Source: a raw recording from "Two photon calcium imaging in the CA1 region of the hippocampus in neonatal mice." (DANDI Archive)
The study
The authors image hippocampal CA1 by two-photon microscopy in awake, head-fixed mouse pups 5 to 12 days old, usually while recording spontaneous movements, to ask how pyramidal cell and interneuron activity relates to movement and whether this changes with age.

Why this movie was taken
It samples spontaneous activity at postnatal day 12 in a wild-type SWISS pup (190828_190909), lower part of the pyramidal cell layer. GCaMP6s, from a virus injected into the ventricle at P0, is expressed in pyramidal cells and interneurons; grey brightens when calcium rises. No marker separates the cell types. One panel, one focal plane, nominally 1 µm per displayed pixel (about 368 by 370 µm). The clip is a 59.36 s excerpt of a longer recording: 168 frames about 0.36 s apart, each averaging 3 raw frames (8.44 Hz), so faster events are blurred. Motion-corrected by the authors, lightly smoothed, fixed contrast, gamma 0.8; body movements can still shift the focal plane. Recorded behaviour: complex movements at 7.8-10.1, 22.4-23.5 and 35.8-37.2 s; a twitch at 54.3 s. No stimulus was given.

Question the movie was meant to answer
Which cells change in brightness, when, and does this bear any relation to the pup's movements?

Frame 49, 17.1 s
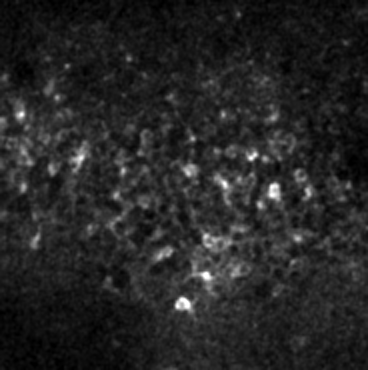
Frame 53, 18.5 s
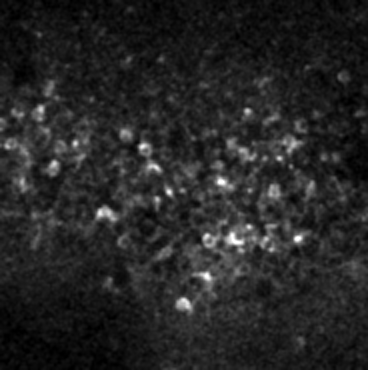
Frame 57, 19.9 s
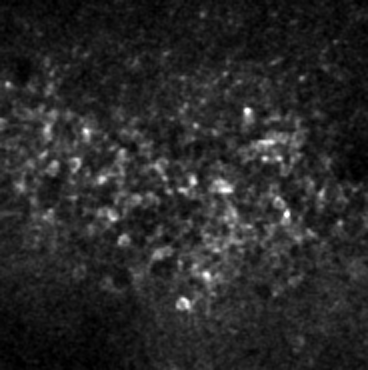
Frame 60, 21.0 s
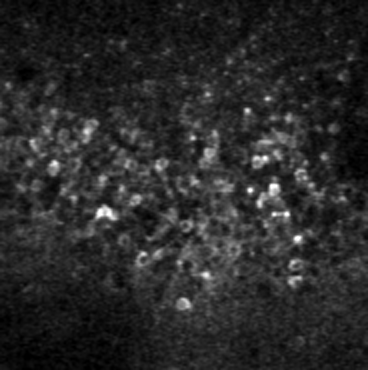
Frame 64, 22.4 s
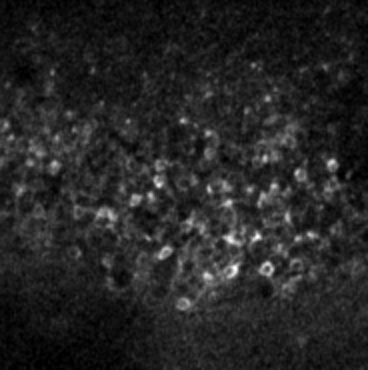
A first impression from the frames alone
The same three cells may fire in the same order in both build-ups. Seen: in the first build-up the right-of-centre cell is bright at 16.7 s, the soma below the branched neuron at 17.1 s and the arched left soma by 17.4 s. In the second the order repeats: 53.0 s, 53.3-53.7 s and 54.0 s. The cells lie far apart, and the lags are similar, about 0.7 s and 1.0 s in total. Inference: a repeated sequence would say more than the reused group proposed in the summary, because it implies ordered connectivity or a shared timed input at P12. Caution: the triplet was picked afterwards, three cells match order by chance one time in six, and some of them fire again inside the first build-up.

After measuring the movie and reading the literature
Three cells repeated an order, as chance predicts
Three brain cells in a 12-day-old mouse pup did light up in the same order in two bursts of activity, but shuffling cell identities gives about as many equally good three-cell matches, and two of the cells lost their delay when they lit up together a third time.

The decisive test, order across every build-up of the session at full frame rate, could not be run. What follows rests on two build-ups in one 59 s excerpt.

In this P12 pup, CA1 shows two periods, roughly 14-22 s and 50-55 s, in which more and more cells become active. The first reader saw three separated somata brighten in the same order in both, and that is right for 3 of 3 cells in 2 of 2 build-ups. Cell A, right of centre, led; B, below the branched neuron, followed; the arched C came last, at half-rise frames 47.8, 48.3, 49.9 and 149.5, 151.3, 152.5. Residual motion was at most 0.2 px and A is separate from its movement-active neighbour. Total delays, 0.73 and 1.07 s, match the reader's. The steps do not: A led B by 0.18 s once and 0.65 s the other time, the first being half a displayed frame.

The inference of ordered connectivity or shared timed input is not supported. A and C fired together a third time, at frame 59.4, without a lag and without a clear new onset in B; B also fired alone near 25 s. The periods hold so many activations that a match is expected: I counted 6 triplets as tight as the reported one, against 6.85 when cell identities were shuffled, and 99% of shuffles held at least one. In up to 34 shared cells, order in one period did not predict order in the other, and 28 shared cells is what independence predicts (27.9). Onsets did not sweep across the field.

Several measurements lean the other way. Among only the 15 strongest shared cells, triplets were 2 against 0.6 expected (p 0.16), or 3 against 0.75 with a looser tolerance (p 0.06). Pair order was above chance at some detection thresholds and not others. Eleven distant pairs, A-C among them, co-fired at least three times against 5.0 expected (p 0.04). The triplet test finds 12 injected cells in 92% of trials but 5 cells in only 32%, so a small loosely ordered group is not excluded.

In other P12 movies, 0 of 3 showed excess triplets, though one had an unsupported pair-order excess. The source paper, in the passages read, does not examine cell order. The nearest paper, PMC9762703, found near-random recruitment in CA1 bursts at P10-12. It tested membership, not order; this clip agrees with it. Verdict: a true sighting, best explained by selection after the fact.

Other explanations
1. A small subset, A and C perhaps included, with preferred co-firing or loose order (about 12%). For: the pair-order and co-firing results. Against: threshold dependence, A-C synchrony at frame 59, population rank correlation about zero. Not excluded, because power for small groups is limited: triplet count 32% for 5 injected cells, 64% for 8, 92% for 12; pair order 3%, 20%, 47%.

2. A fixed chain A-B-C (about 2%). Against: A-B lag changes 3.5-fold, B fires alone, A and C fire together with no lag.

3. A spatial wave across the field (about 1-2%). Against: onset time does not correlate with x or y in either build-up, all p>0.1.

4. Motion, focus or neighbour cross-talk (about 1-2%). Against: shifts at most 0.2 px, clean transients, A-C 175 px apart. Axial motion cannot be measured in one plane.

Processing: averaging of 3 raw frames cannot create the transients but limits the first A-B lag. The excerpt (504 of 12,500 raw frames, two build-ups) is what makes a chance repeat impossible to separate from a rare real one.

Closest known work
Nearest: PMC9762703 (opened), two-photon CA1 imaging in mice at P3-4, P10-12 and P17-19. At P10-12 network bursts recruit pyramidal cells in a virtually random manner and recurring patterns (motifs) are fewest, becoming more stable later. Same: region, age, indicator, and whether bursts reuse cells. Differs: motifs are sets of co-active cells per bin, not onset order; Emx1 cells; mostly under nitrous oxide. What is left as new here: only a negative order test in one clip.

PMC6408330 (opened): rat CA1 replay and theta sequences emerge gradually from P17 to P32; place-cell electrophysiology, older rats.

PMC3689151 (opened): CA3 ex vivo spike sequences exceed cell-identity surrogates, the excess falling with wider time frames; slices, 2 ms frames.

PMC9363116 (opened): source paper.

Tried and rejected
- Core-window rank correlation (about frames 45-55 v 147-158): 0.81, p 0.015 with 8 cells, three of them the triplet; 0.80, p 0.10 with the 5 others; 0.43, p 0.21 at a looser threshold. Across window and threshold choices it ran from -0.9 to 0.86. Rejected as window-picking.
- Main movie, four busiest windows: 1 of 6 pairs positive, build-up 2 v the window near 31-37 s (7 cells, rho 0.86, p 0.01); build-up 1 v 2 gave 0.04 (24 cells, p 0.84). Uncorrected and few cells.
- Pair order of the first half of build-up 1 v build-up 2: 50% (p 0.53), 69% (p 0.012), 77% (p 0.035) at rising thresholds; first v second half of build-up 1: 50%, 54%, 75% (p 0.56, 0.33, 0.07). Suggestive, threshold dependent.
- Looser triplet counts (p 0.045-0.08) did not require per-step lag agreement; superseded by checks.
- Best same-shift search over all offsets in the main movie: p 0.25-0.53.
- Spatial wave: none.

